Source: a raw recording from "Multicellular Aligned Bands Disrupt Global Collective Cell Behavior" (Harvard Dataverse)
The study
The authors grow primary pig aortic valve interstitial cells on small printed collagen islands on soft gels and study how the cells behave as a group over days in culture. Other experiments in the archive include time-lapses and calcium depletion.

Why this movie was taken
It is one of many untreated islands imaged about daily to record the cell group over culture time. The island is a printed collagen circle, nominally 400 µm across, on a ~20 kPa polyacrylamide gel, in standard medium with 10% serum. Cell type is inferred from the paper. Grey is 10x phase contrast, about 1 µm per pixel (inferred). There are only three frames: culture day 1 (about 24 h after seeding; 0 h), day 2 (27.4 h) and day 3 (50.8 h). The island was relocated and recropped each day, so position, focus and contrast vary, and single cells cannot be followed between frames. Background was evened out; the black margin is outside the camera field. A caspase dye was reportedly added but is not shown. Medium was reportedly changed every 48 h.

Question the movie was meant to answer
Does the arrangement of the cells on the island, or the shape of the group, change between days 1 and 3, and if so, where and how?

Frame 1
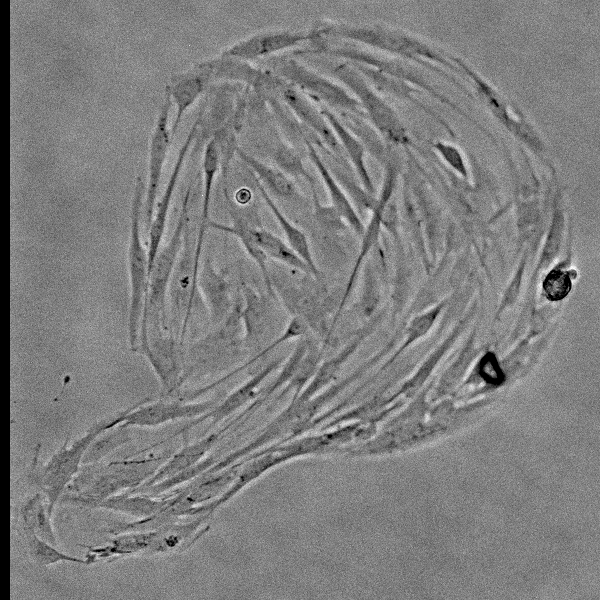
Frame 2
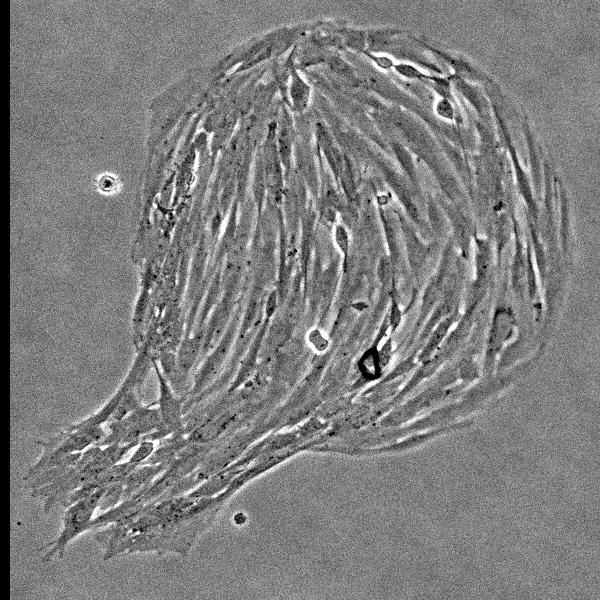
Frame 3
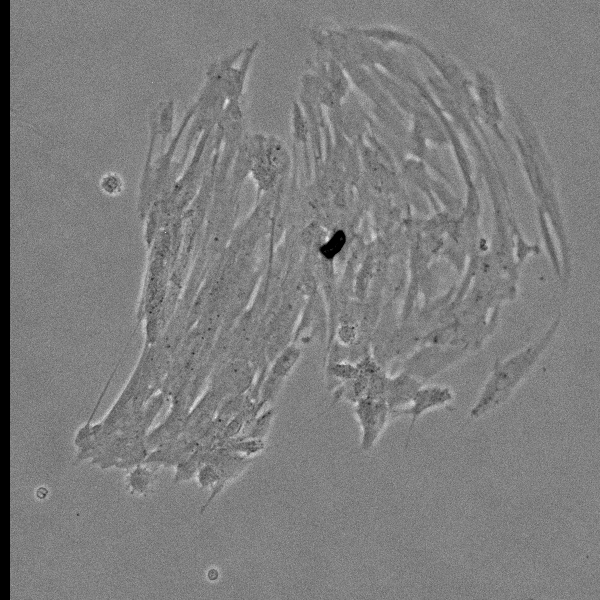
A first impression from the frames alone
A particle riding on the sheet may record large hidden cell transport that reverses direction around the rupture. Seen: a similar dark, compact particle lies on the cells in all three frames while the disc outline stays in register. By eye, using the nominal disc width as scale, it moves very roughly 100 µm inward and toward the tongue from day 1 to day 2. It then moves a similar distance away from the lower gap, ending on the bridge between the two clefts. Inference: if it is one particle stuck to cells, material moved a quarter of the disc width per day while the footprint hardly changed. The second move would fit recoil or retraction of the severed stream toward the surviving bridge. Such transport would also offer a route to alignment by flow as well as by local guidance. Its profile changes from an open ring to a bean shape, so it may have rolled, been moved by fluid, or be a different particle.

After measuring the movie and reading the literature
A drifting debris grain, not reversing tissue flow
On one valve-cell island a very dark speck moved about 100 micrometres between the first two days, and a speck that may be the same one lay another 100 micrometres away on day three, but the path turned rather than reversed and nothing shows that the cell sheet moved with it.

What speaks against the claim comes first. The path does not reverse: it turns by 77 degrees while distance from the disc centre falls throughout, 190 to 120 to 9 px. The test that the day 3 grain is the day 2 grain came out neutral: their outlines overlap by 0.77, and unrelated dark bodies reach 0.76. The test that the sheet itself moved could not be made to work on daily frames.

What is seen is one opaque grain on one of four islands. Days 1 and 2 almost certainly show the same grain: an open angular ring, turned 20-28 degrees, with overlap 0.86 against at most 0.76 for five unrelated bodies. On day 3 there is a solid bean of similar length and darkness but narrower. Blurring the ring does not produce it, so it is either the grain lying on another side, or another grain.

The displacement is not a product of cropping. The printed rim fits nearly the same circle each day, within about 7 px, and a fixed mark on the neighbouring island repeats within 5 px. The steps are 123 and 129 px, about 103 and 109 um. Daily sampling does, however, hide the route: a single jump during handling and slow carriage would look the same.

The cause is untested. Speeds of about 4-5 um/h suit crawling cells (established knowledge), and the gentle rotation on days 1-2 argues against free washing. A round body beside the island hardly moved from day 2 to 3: 4 px in the crop, about 11 px against the rim. Against carriage along cell streams, the steps lie about 20-50 degrees off the local cell axis, and on days 1-2 the grain turned opposite to the cells; a grain held at one point need not follow that axis. Patch matching recovered 35 of 35 artificial shifts but could not separate real days from a different island, which is uninformative about flow rather than evidence against it.

No grain crosses an island in the three other movies. Transport of attached beads by single cells (PMC5299216) and retraction of torn contractile sheets (PMC10008632) are known. The source paper could not be read; its record mentions no particles.

Verdict: probable debris that truly changed place, reversal not confirmed, transport undecided. I label it an artefact as a tracer, at about 60%. The fair test is many matrix-coated beads with labelled nuclei, imaged every 10-30 minutes through rupture.

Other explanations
1. Carried by a few crawling cells without coherent sheet flow, about 28%. For: ordinary speed; gentle rotation on days 1-2. Against: motion oblique to the cells; changed profile on day 3.
2. Coherent sheet transport, second step by retraction after rupture, about 8%. For: step 2 goes away from the new lower gap. Against: no reversal of heading; large sideways component. Untested: patch matching recovered 35 of 35 synthetic shifts, but real days gave median peaks 0.40 against 0.37 for a different island. Distinct matches (best/second peak above 1.2) were 10 on days 1-2 (null 7) and 5 on days 2-3 (null 7), with no coherent vector except two patches containing the grain. This neither supports nor excludes flow.
3. Different grain on day 3, about 35% (a question of identity that overlaps the causes above). For: solid bean, smaller area, outline no better matched than unrelated bodies. Against: one such object per day, similar length and opacity.
4. Framing, optics or sensor dust, below 2%. Against: registration within about 7 px; the grain rotates by 20-28 deg; the path is about 17 times the framing error.

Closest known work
Nearest opened: PMC10008632 (passages): smooth muscle sheets tear; image velocimetry gives about 150 um/h beside an opening hole, then retraction. Same: contractile sheet, rupture, retraction. Different: flow measured directly in time-lapse, no foreign grain.
PMC5299216 (passages opened): beads bound to 3T3 lamellipodia are carried rearward by actin flow. Same: cells move an attached object. Different: 1 um coated beads on one cell, not a ~30 um grain over days.
Not opened, search opening only: PMC8478414, fibroblasts on circular patterns, radial alignment; PMC9120158, antiparallel endothelial streams; PMC10372565, fibroblast motion on ridged defect patterns. None of these openings mentions a carried particle.
Left as new: nothing established; only an anecdote of one moving grain.

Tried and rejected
Patch correlation for sheet displacement: works on synthetic shifts (35/35) but near the other-island null on real days. Small unrotated grain template: ambiguous (0.58 vs 0.56 on days 1-2, 0.47 vs 0.46 on days 2-3); replaced by rotated outline overlap with unrelated bodies as null. My earlier statement that days 2-3 match only with mirroring was wrong: 0.71 mirrored, 0.69 unmirrored. Background specks as fixed marks in the main movie: none usable. Footprint areas from a check include debris and the crop edge and are not used. Ending 9 px from the fitted centre is post hoc and not treated as centring.

